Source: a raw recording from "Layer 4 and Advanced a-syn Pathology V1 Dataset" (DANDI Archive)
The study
Alpha-synuclein preformed fibrils, which seed Lewy-like aggregates, were injected into mouse primary visual cortex (V1), and neuronal calcium was imaged there in vivo months later, to follow activity in layer 4 and, in other mice, at advanced pathology.

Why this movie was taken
It is one of many runs in the collection, not chosen for its content. A live Scnn1a-Cre:GCaMP8s mouse was imaged by two-photon microscopy 5 months after injection; the file does not say whether it received fibrils or was a control. The run is labelled DG, read as drifting gratings; stimulus times are not stored. GCaMP8s, mainly in layer 4 excitatory neurons, brightens when they fire and does not label aggregates. Left: fluorescence, fixed contrast. Right: same field, dF/F against each pixel's 30th percentile in this clip, black 0% to white +190%; fine speckle is noise, embossed edges are tissue motion. The clip is 59.6 s from a longer run (raw frames 556-1155 of 1500, 10 Hz), 4 frames averaged into each (0.4 s), so fast events are blurred. Frames were rigidly aligned (largest shift 13 px), downsized and smoothed; bleaching was not corrected. Scale unknown; the picture may be rotated or mirrored.

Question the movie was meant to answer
How does the activity of labelled V1 neurons vary over time and across the field during a visual stimulation run?

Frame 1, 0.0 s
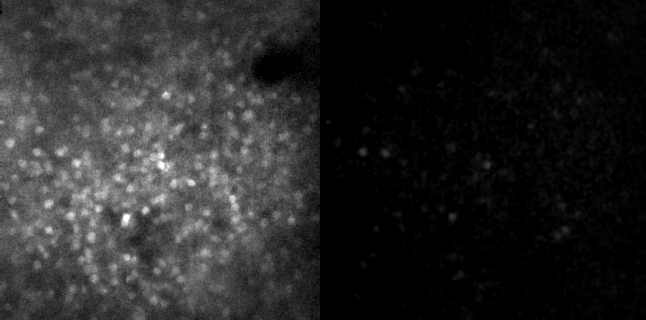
These are mostly layer 4 excitatory neurons of mouse V1, the main cortical target of visual input relayed from the retina through the thalamus. In general, thalamic and local recurrent excitation drives them to spike while local inhibition limits how many fire. Each spike opens voltage-gated calcium channels, and GCaMP8s brightens as it binds the incoming calcium, so a rise in dF/F reports recent firing. In mouse V1, cells preferring different grating orientations are largely intermingled, so a grating should recruit a scattered subset. The run probes which cells fire and when. Seeded alpha-synuclein can disturb synapses and excitability, but this animal's treatment is unknown and aggregates are not labelled.

At this moment the population is mostly quiet. Many small, closely packed somata are visible against a hazy glow, probably from neurites and out-of-focus cells, yet few rise above their own baseline. Two nearby somata and a few scattered cells show weak dF/F, consistent with light firing or calcium still decaying from earlier spikes. Brightness in the fluorescence view mainly reflects indicator level and resting calcium: several of the brightest cells show little dF/F. The large unlabelled gap near the tissue edge is probably a blood vessel. Whether a grating is on is unknown.

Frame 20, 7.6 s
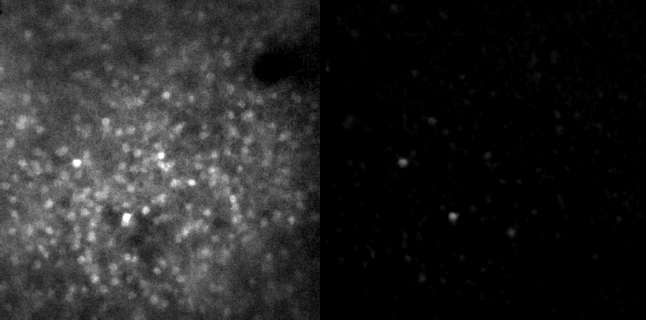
Layer 4 firing stays sparse, but the active cells turn over within seconds. The two somata weakly active at the start fade by 1.2 s, consistent with a few spikes followed by calcium clearance. At 2.8 s, with the tissue still, one soma toward the margin farthest from the large gap switches on abruptly and stays raised until about 4.8 s, a clear short burst.

The haze between cells rises by about a fifth at 3.6 s, just before the tissue jolts and the somata smear at 4.0 s, and is gone by 6.0 s. The honeycomb dF/F during the jolt is mostly displacement, perhaps because the mouse moved. The haze began while the somata were still sharp, so some neurite calcium is likely, with motion adding to it.

Through 5.2 s several scattered somata stand out, including the very bright one beside the dark patch among the somata. Most dim by 6.4 s, while that cell stays elevated through 7.6 s, suggesting repeated spiking. Another soma brightens strongly from 7.2 s, after the jolt had settled, so it is probably really firing.

Movement-linked arousal can raise V1 activity in other recordings, and a grating could recruit such a subset; neither cause can be assigned here.

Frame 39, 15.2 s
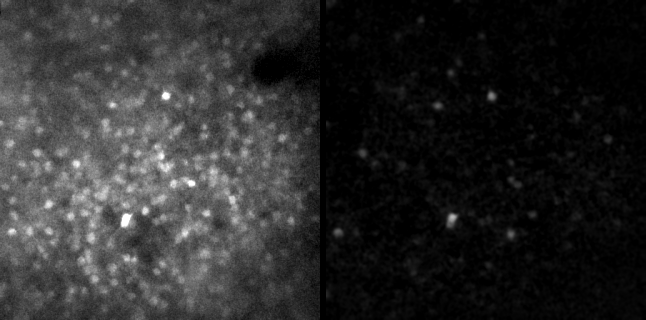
Layer 4 keeps recruiting a small, changing subset of neurons while one site stays active. The soma that brightened just before 7.6 s fades by 10.0 s as a near neighbour flares from 8.4 s; the neighbour dips at 10.0 s, rises again and lasts to about 14 s, consistent with separate bursts. From 11 s more scattered somata join, raising the active number roughly threefold; one near the tissue edge is bright then but weak by 12.8 s, whereas others last until 14.0 s. By 15.2 s another soma is firing strongly, along with one at the opposite side.

The bright soma beside the dark patch is elevated in every frame, probably from repeated spiking. At 10.8 s a second lobe touching it lights up abruptly from near its own baseline, while the first lobe was already active. The tissue does not move, so the two lobes are probably two neurons in contact, the second newly recruited, rather than one cell filling its process.

The diffuse haze jumps by about a fifth at 10.8 s and by about a tenth at 14.8 s, with somata staying in place and sharp. Displacement explains this poorly; brief shared input to neurites is more likely, though such light carries no cell identity. The staggered somatic firing would fit differing stimulus preferences or spontaneous activity.

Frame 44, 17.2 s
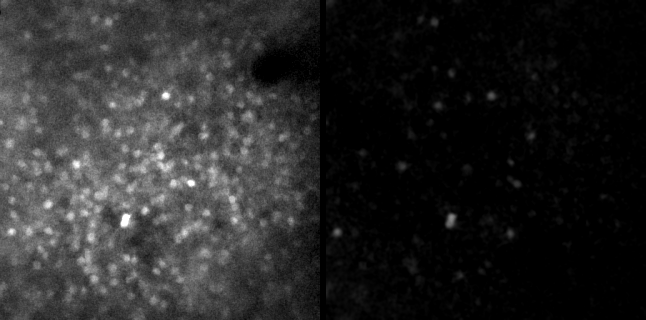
Layer 4 is handing activity from one small set of neurons to another. The soma that fired strongly at 15.2 s dims gradually but is still raised at 17.2 s, as is one at the side of the field, which dips and recovers. In other recordings GCaMP8s signals from isolated spikes usually decay within about a second, so such slow fades probably include continued spiking.

At 16.4 s a soma near the tissue margin switches on beside a weakly active neighbour. Another among the packed cells strengthens by 16.8 s; both remain raised at 17.2 s. Their onset coincides with a field-wide rise of nearly a fifth that appears within 0.4 s and decays by 17.2 s. Somata stay sharp and in place, and the haze between them rises far more than their contrast does, so this is unlikely to be a brightness or focus change. Brief synchronous calcium entry into neurites is the better reading; in other V1 recordings neuropil signals are coherent over at least 200 µm [PMC5519560].

The two lobes beside the dark patch both stay high.

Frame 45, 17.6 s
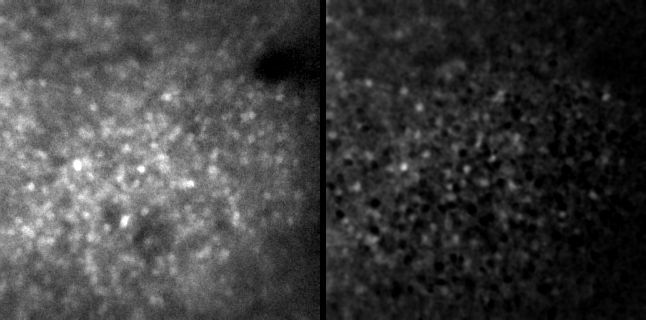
The cortex has probably shifted in depth under the microscope, so within 0.4 s the focal plane samples partly different layer 4 neurons. Many somata fade or vanish while others appear between them, the gap near the tissue edge changes shape, and the dark patches among the cells broaden, as vessels cut at another depth would. The dense dark pits in dF/F fit resting cells leaving the plane. Synaptic inhibition is a poor explanation, because cells already near resting calcium have little signal to lose.

The mouse probably moved, as suspected at 4.0 s, though no behaviour is recorded here. The persistently active cell narrows and loses its dF/F, but this cannot be read as the end of its firing. A soma that was weakly active at 17.2 s now looks larger and brighter; it may be firing more, or be cut nearer its middle. The raised haze could include movement-related neurite calcium, but the depth change could produce it too.

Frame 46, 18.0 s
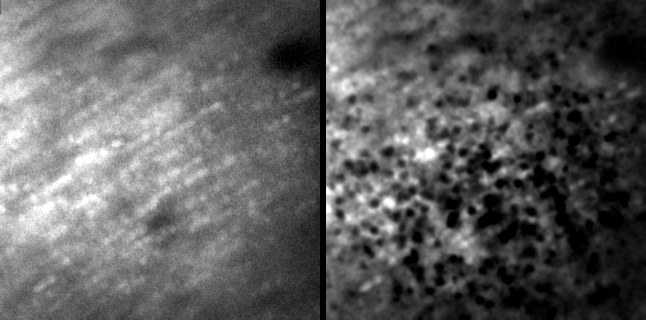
The brain is now moving sideways as well as, probably, in depth, which strengthens the case that the mouse made a vigorous movement starting around 17.6 s. Layer 4 somata that were compact are drawn into parallel streaks within one 0.4 s average, and the vessel-like gap changes outline again. Dark pits at resting cell positions have become denser, as expected when somata smear away or leave the plane, so they do not show silencing.

The haze between somata also rises steeply, most on the side away from the gap. Smearing spreads light from cells into their surroundings but should not add much overall, so this brightening probably needs either a brighter depth of tissue or real calcium entry into neurites. Locomotion and arousal do boost V1 activity in other recordings, making the second plausible. The enlarged soma from 17.6 s lies near a bright smear, but its firing cannot be judged until the tissue settles.

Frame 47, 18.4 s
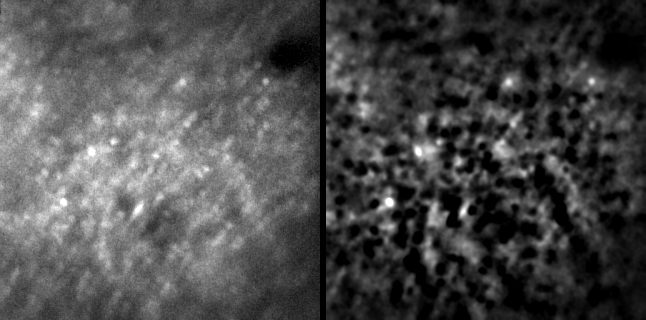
The cortex is slowing in a sideways displaced position, about 6% of the field's width from rest, and its depth is only partly restored. Many layer 4 somata are compact again, although those toward one side still look drawn out, so some movement continues. The resting arrangement of cells and dark patches is now recognisable as a shifted whole, so the dense pits at resting positions mostly mark where familiar neurons used to sit; some residual depth offset remains.

The haze between somata falls sharply within 0.4 s but is still about a third above its usual level. GCaMP8s could lose part of a neurite signal that fast, but a fall as the plane approaches its earlier depth fits better, so the neurite-calcium explanation at 18.0 s now looks weaker.

Two bright smears have condensed into compact, strongly raised somata, and a few others stand out. Displacement alone can put a bright cell over dim tissue, and brightly labelled cells newly in the plane would look the same, so their firing cannot be inferred. The elongated bright profile beside the dark patch lies where the two-lobed profile should be after the shift, so it is almost certainly that one.

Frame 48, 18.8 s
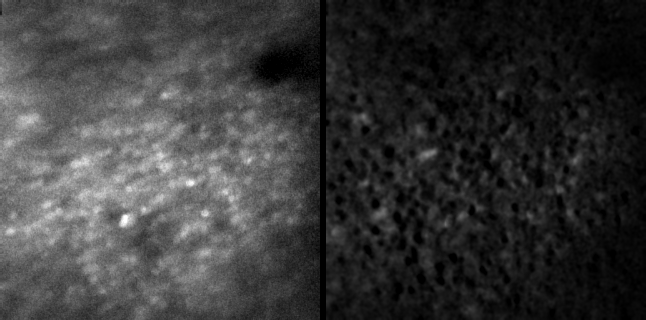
The cortex returns to its usual sideways position and approaches its earlier depth. The packed layer 4 somata reappear in place, the pits at resting cell positions shrink, and the dark patches among the cells narrow. Many somata are still drawn out in one direction and some pits remain, so the tissue has not fully settled.

The two strongly raised somata of 18.4 s have lost most of their dF/F, leaving at most a weak streak near one. Somatic GCaMP8s calcium rarely clears that completely in 0.4 s, so displacement or cells from another depth explains most of that brightness, and the firing suggested then is less likely. The haze falls again as the tissue resettles, further favouring motion over neurite calcium, but it is still about a fifth above its usual level.

The compact bright profile beside the dark patch is the two-lobed one. Its dF/F is low, especially in the first lobe, but smearing and residual displacement could hide activity. Whether any population response outlasts the movement cannot be judged until the tissue is still.

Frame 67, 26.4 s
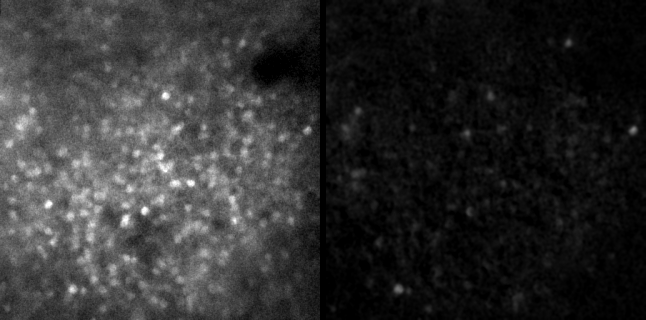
Layer 4 has returned to its earlier plane with about ten somata active, and its longest-active site then falls quiet while others take over. By 19.2-20.0 s the somata are sharp and the resting-cell pits are gone. A scattered set raised in those first frames, most of it absent before the movement, fades over one to three seconds; this may be firing recruited around the movement, though their onsets are hidden by it.

Both lobes beside the dark patch are clearly raised again by 20.0 s, so their low dF/F at 18.8 s was probably a motion effect. They fade unevenly through 21-23 s and are near baseline by 24.0 s. A decline over seconds, with the tissue steady, outlasts typical GCaMP8s clearance and suggests spiking that tapers off in both neighbours.

By 24.0 s two widely separated somata, one near the large gap, have switched on, and both remain raised at 26.4 s. Another is briefly raised around 25.2 s, and one at the far margin is newly bright by 26.4 s. The haze also jumps by nearly a fifth at 23.6 s and decays by 24.8 s with no displacement, probably a brief synchronous input to neurites. Scattered recruitment could reflect grating preference or spontaneous activity; the movement left no large, lasting increase.

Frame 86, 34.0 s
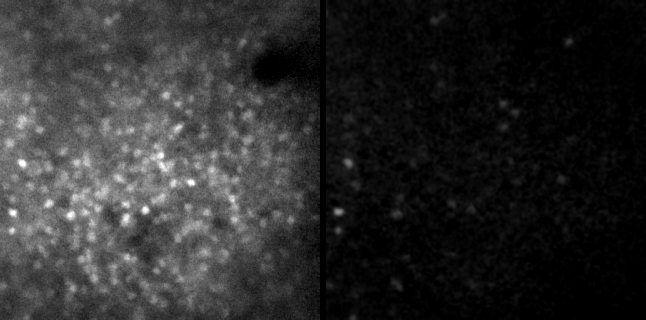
Layer 4 passes through a lull, then recruits a largely new set of neurons. The soma at the far margin is near baseline by 30.4 s, and one of the two cells that switched on by 24.0 s is weak by 31.6 s; the other, near the large gap, stays raised throughout. Their slow fade suggests spiking that tapers off. The two-lobed profile beside the dark patch stays at baseline for the whole interval. Two separate somata close to it are raised instead: one across the dark patch, most active from 27 to 29 s, and one just beside the lobes, strengthening to about 33 s.

By 31.6 s a close trio and several scattered somata rise, and at 32.8 s more join, mostly toward one side. Most are weak by 34.0 s, while one of that side's cells stays bright and another newly fires strongly beside an already active neighbour. The tissue stays sharp, so these local rises are probably real firing.

The haze jumps by about a sixth at 28.4 s, decaying within 0.8 s, and is mildly raised at 32.4-33.2 s as most of the new cells join. With no displacement, this probably reflects shared input to neurites, and near-coincident onsets point the same way: a grating or a spontaneous network event.

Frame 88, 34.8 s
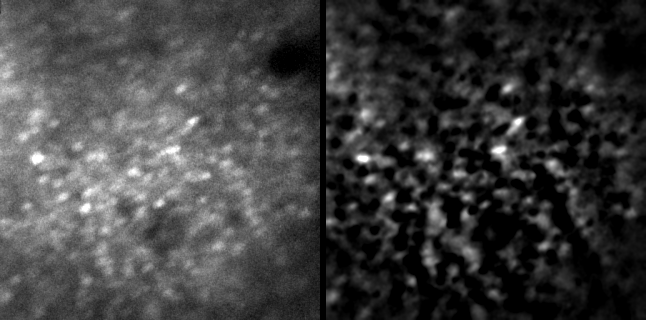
The cortex is moving again, probably because the mouse moved, and this time most of the displacement looks sideways. Layer 4 somata begin to smear at 34.4 s. By 34.8 s recognisable bright cells, the dark patches among them and the vessel-like gap have all shifted in the same direction by a similar amount. Known cells now overlie normally dim tissue, so their high dF/F is largely displacement, and the pits mark where they used to sit, not inhibition. Streaked somata suggest movement within the 0.4 s average; some depth change is also likely, since many smaller cells are faint.

The strongly firing soma of 34.0 s has already dimmed by 34.4 s, before the large shift, consistent with a brief burst ending, although smearing could contribute. A central soma rises at 34.4 s and probably reappears, displaced, at 34.8 s; it may be firing. The raised haze cannot be separated from motion, so no arousal-linked population response can be claimed.

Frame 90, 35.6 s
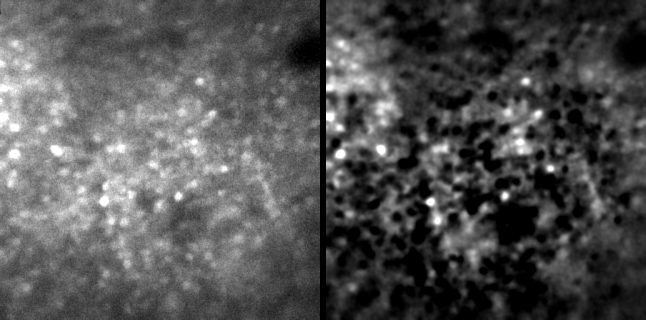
The cortex shifts further in the same direction by 35.2 s, then holds this displaced position through 35.6 s, as if the mouse is holding a new posture. Layer 4 somata, faint at 35.2 s, are compact again at 35.6 s. Resting-cell pits persist, as expected while the tissue stays displaced.

Several somata brighten between 35.2 and 35.6 s, including one already bright before the move, the cell beside the dark patch and one nearer the large gap. Lateral position barely changes meanwhile, so sideways displacement cannot explain this rise. It could be shared firing, perhaps linked to arousal, but sharper focus would also brighten many cells at once.

Haze and somata also brighten on the side opposite the gap. Some of those cells have probably come in from beyond the field's edge, where the clip gives them no baseline, so their high dF/F does not establish firing. A real population response would show as raised calcium in familiar cells once the plane returns.

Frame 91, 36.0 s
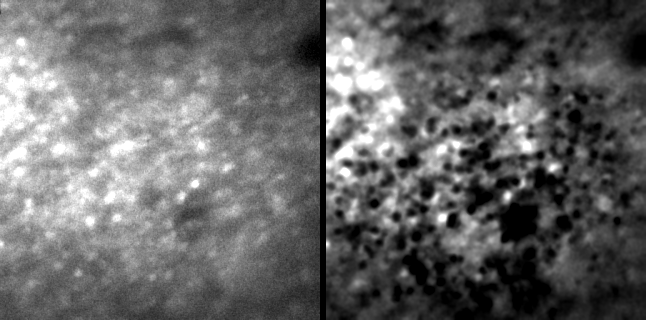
The cortex is moving again, probably with another change in depth, so the plane cuts partly different layer 4 tissue. Several compact bright somata of 35.6 s dim or disappear, others appear between them, and the thin process on the gap's side is lost. Vessel-like dark patches shift comparatively little, so sideways motion alone explains this poorly. Many somata are drawn out along a common diagonal, suggesting motion within the 0.4 s average. The held posture suggested at 35.6 s was therefore, at most, a brief pause.

Because so many bright cells change together, sharper focus now looks a better explanation than shared firing for their rise at 35.6 s. Somata and haze brighten steeply on the side opposite the gap, much as haze did at 18.0 s before collapsing within 0.4 s. Brightly labelled tissue entering the plane is the likelier cause; arousal-linked calcium in neurites could add to it. Persistent resting-cell pits still mark displacement, not silencing.

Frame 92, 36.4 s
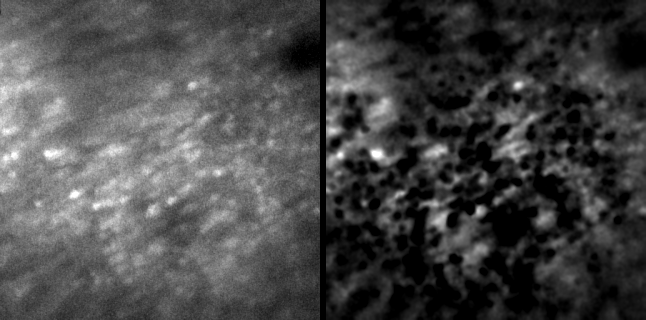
The cortex has begun to swing back sideways, from about 13% to 9% of the field's width away from rest, and the plane has left the brightly labelled depth it crossed at 36.0 s. The familiar arrangement of layer 4 cells is recognisable again as a shifted whole, so the plane is probably near its resting depth. Somata and haze on the side opposite the gap lose most of their raised signal within 0.4 s, and the rest of the field dims too. GCaMP8s could shed some neurite calcium this quickly, but such a broad drop, along with the loss of many bright somata, repeats the fall at 18.4 s and favours a depth change. A small arousal-linked contribution cannot be excluded.

Somata are drawn out more strongly along the same diagonal, and the dark patch among the cells blurs. Resting-cell pits become denser, as expected while familiar neurons stay displaced; they do not show silencing. A few compact somata remain bright. The one on the side opposite the gap sits where a cell already active at 34.0 s would now lie, so it is probably that neuron still firing; the others cannot be judged.

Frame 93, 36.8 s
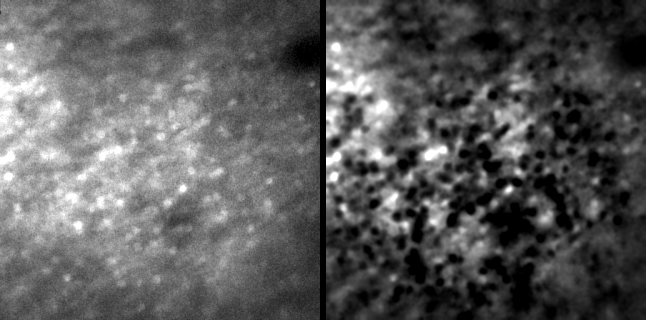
The cortex has slowed, and the plane probably cuts the brightly labelled depth again, so its exit at 36.4 s was brief. Layer 4 somata that were drawn into diagonal streaks are now mostly compact, small and numerous, and the vessel-like gap and the dark patch among the cells are sharper.

Haze and somata on the side opposite the gap brighten steeply within 0.4 s, with a weaker rise across much of the field. GCaMP8s can rise this fast, so arousal-linked calcium in neurites remains possible. Yet this region was bright at 36.0 s, dim at 36.4 s and is bright again now, a reversal more easily explained by tissue rocking through depth than by calcium entering, clearing and re-entering.

Resting-cell pits persist at their old positions, some shallower beneath the haze, so familiar neurons are still displaced or out of plane. The bright compact somata, including several near the field's edge, therefore lack a matching baseline, and their firing cannot be judged.

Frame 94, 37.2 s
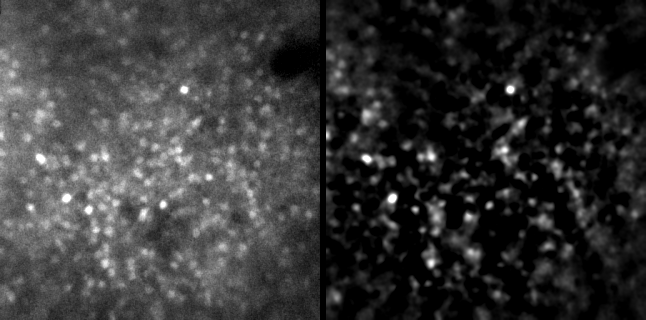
The cortex has returned to its resting depth but is still displaced sideways by about 6% of the field's width. Layer 4 somata are compact, and the whole familiar arrangement of cells, dark patch and gap is present, simply shifted together. Haze and somata on the side opposite the gap lose most of their signal within 0.4 s, and the haze across the field falls to only about 5% above its usual level. This is another rapid reversal of the same glow, now as the resting plane returns, so it further favours tissue rocking through depth over calcium entering and leaving neurites.

Dark areas in dF/F still riddle the packed cells because familiar neurons lie off their baseline positions; they do not show silencing.

A few compact somata show very high dF/F, three most strongly, and displacement over dim tissue exaggerates all of them. Followed to their own resting places, one is a neuron already active at 34.0 s that is still clearly raised, while the other two are raised only modestly. Its neighbour that fired strongly at 34.0 s also remains raised, and a few cells elsewhere have newly joined. Activity is therefore still sparse and cell-specific in the midst of the movement, with no broad response.

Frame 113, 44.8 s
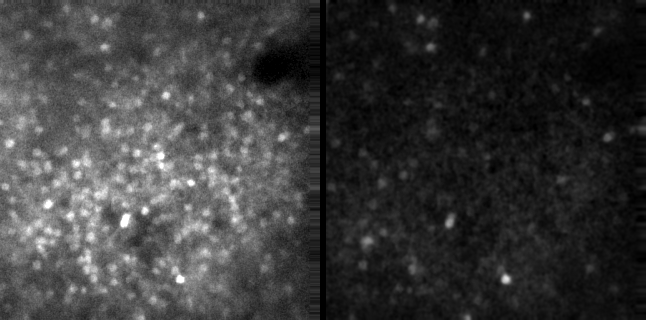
Layer 4 comes through a long, stop-start bout of movement with firing still confined to scattered cells, but with more of them active than before. Somata streak at 38.4 and most severely at 39.6-40.0 s, and are sharp in their resting pattern by 41.2 s. A second jolt smears them at 43.6 s, and they are compact by 44.0 s, probably because the mouse kept moving. The cortex itself only creeps home: the frames are recentred from 38.4 s, yet the tissue is still displaced by about 4% of the field's width then and 3% at 44.8 s.

The lobes beside the dark patch are raised at 42.4 and 44.8 s. The second lobe starts first, by 41.2 s, and is the stronger at 44.4-44.8 s, again behaving as a separate neuron. A soma toward the far margin, raised modestly from 41.2 s, becomes strongly active at 44.8 s. A small cluster brightens most during the jolt, so depth contributes to its signal.

By 44.0-44.8 s the haze stands about 15-20% above its usual level and more somata are raised than at any steady time earlier, several of them near the tissue margin. Several stay raised from about 41 s, which a small lasting depth offset would produce. Arousal or a stimulus could add real firing; in other recordings running raises layer 4 activity during visual stimulation but hardly in darkness [PMC5030095].

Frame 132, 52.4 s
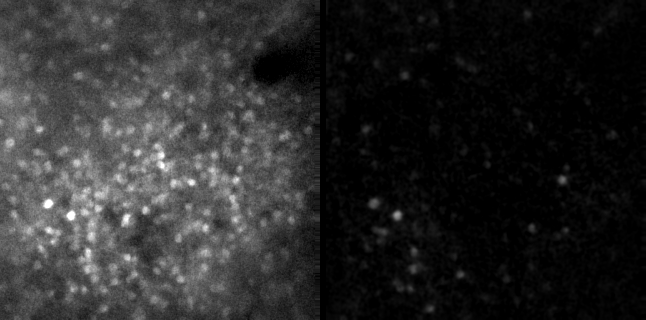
Layer 4 hands activity to another small group of neurons while the tissue makes repeated brief excursions: jolts that smear somata at 45.2 and 46.4 s, then shifts at 48.8 and 51.2 s that are probably in depth. The far-margin soma and the lobes beside the dark patch dim through 47.2 s and reach near baseline by 50.0 s, suggesting tapering spiking. By 47.2 s one soma beyond the dark patch and another in the packed cluster are strongly raised; both weaken by 52.4 s without going fully quiet.

The haze climbs by about a sixth over 47.6-48.4 s while the somata stay largely in place, and is back to its usual level by 49.2 s, so the increase that followed the long movement lasts only about eight seconds. Neurite calcium could explain part of it.

At 48.8 and 51.2 s resting-cell pits appear though the vessel-like gap barely moves sideways. Several of the same bright somata appear both times but are missing at 50.0 and 52.4 s, so the plane probably visits a similar depth twice rather than the cells firing twice. The mouse may have moved.

One cluster soma, bright by 48.8 s, remains raised at 50.0 and 52.4 s in its resting place, so its firing is probably real. By 52.4 s a neighbour is raised, and a cell toward the gap's side strengthens after weaker activity. Their drive is unknown.

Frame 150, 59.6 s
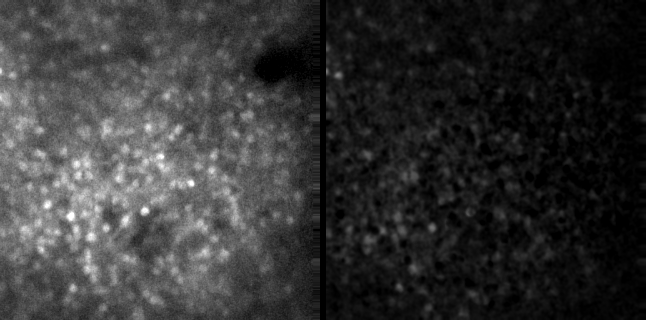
Layer 4 runs through one more sparse bout of firing before the tissue shifts again, probably in depth. The cluster soma bright at 52.4 s fades by 54.8 s, while a close pair in that cluster, a soma near the tissue margin and one beyond the dark patch strengthen, joining the still-active cell on the gap's side. Most of this group is raised together at 56.0 s and stays so at 57.2 s, when the somata are sharp and the haze is low, so real, repeated firing is likely. The haze itself rises by 10-15% at 55.6-56.8 s as the group builds, suggesting shared input, perhaps a grating or spontaneous drive. By 58.4 s all have dimmed together; spiking probably eased, although softer focus contributes.

From 58.8 s the plane shifts; by 59.6 s haze rises and resting-cell pits return, with the vessel-like gap hardly displaced. Two bright somata seen at 54.8 s but weak or absent at 57.2 s reappear, favouring a revisited depth over renewed firing. Across the clip, somatic activity passes between small groups. Brief field-wide rises in the haze recur even when the tissue is still, so the population probably also shares short synchronous inputs, but these never become a surge of somatic firing.

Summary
Thalamic and local recurrent excitation drives layer 4 neurons in V1, while inhibition limits how many fire; spiking admits calcium, which GCaMP8s reports. Here the population starts nearly quiet (0.0 s), then activity passes between small, scattered sets of neurons over seconds. Beside the dark patch one bright soma is active from the start and a touching second lobe, probably another neuron, joins at 10.8 s; both quieten by 24.0 s, stay silent through the next lull and rise again at 41-47 s. A largely new set fires at 31.6-34.0 s, and a small group is active together at 56.0-57.2 s. On top of this, the haze between somata jumps by 10-20% several times in still tissue (10.8, 14.8, 16.4, 23.6, 28.4 s) and decays within about a second, probably synchronous calcium in neurites.

Tissue movement, probably the mouse moving, interrupts this at 4.0, 17.6-18.8, 34.4-41 and 43.6 s, with further jolts or depth excursions at 45.2, 46.4, 48.8, 51.2 and 58.8-59.6 s. Resting cells then leave their baseline positions or the plane, producing pits at 18.0 and 36.8 s that do not show silencing. After the longest bout, haze is often 10-20% raised and more somata are active until about 48.4 s; a small depth offset contributes, and arousal may.

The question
Partly. Over time, labelled neurons fire sparsely and in turn, mostly for one to several seconds, with brief field-wide neurite signals superimposed; across the field, active cells are scattered, with occasional close groups. The steady frames at 7.6, 15.2, 20.0-34.0, 50.0, 52.4 and 56.0-57.2 s show this best; 34.0 s shows a few strongly active cells among many quiet ones. Frames at 17.6-18.8 and 34.8-41 s cannot be read directly as firing, although at 37.2 s the resting plane is only displaced sideways, and two cells active before the movement are still raised. Without stimulus times, the movie cannot say whether gratings drove any cell, or reveal orientation preference. Nor can it show an effect of alpha-synuclein: treatment is unknown, aggregates are unlabelled and there is no comparison animal of known treatment.

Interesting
1. The two touching lobes beside the dark patch switch on separately: the first from 0.0 s, the second at 10.8 s, the second again first at 41.2 s. Two adjacent neurons with overlapping, seconds-long activity is the likeliest reading; what keeps them active is unknown. Confidence is fairly high that they are separate, low on cause. Higher-magnification stacks and targeted electrical recording would settle it.

2. Close neighbours are sometimes active together: a trio at 31.6 s and a pair within the wider group at 56.0-57.2 s, each near a modest haze rise. Shared thalamic or recurrent input could explain this; chance could too. Confidence is low to moderate. Correlations against distance over many stimulus-aligned trials, after motion and neuropil correction, would test it.

3. Field-wide haze has two sources. In still tissue it rises within 0.4 s while soma contrast barely changes, as synchronous neuropil calcium would; a spontaneous run from this mouse shows similar rises, so gratings are not required. During movement (18.0, 36.0, 36.8 s) larger surges collapse within 0.4 s as the plane returns, so depth change is the likelier cause. Confidence is moderate for both. Stimulus and behaviour timing, a calcium-independent reference fluorophore and fast volumetric imaging would distinguish them.

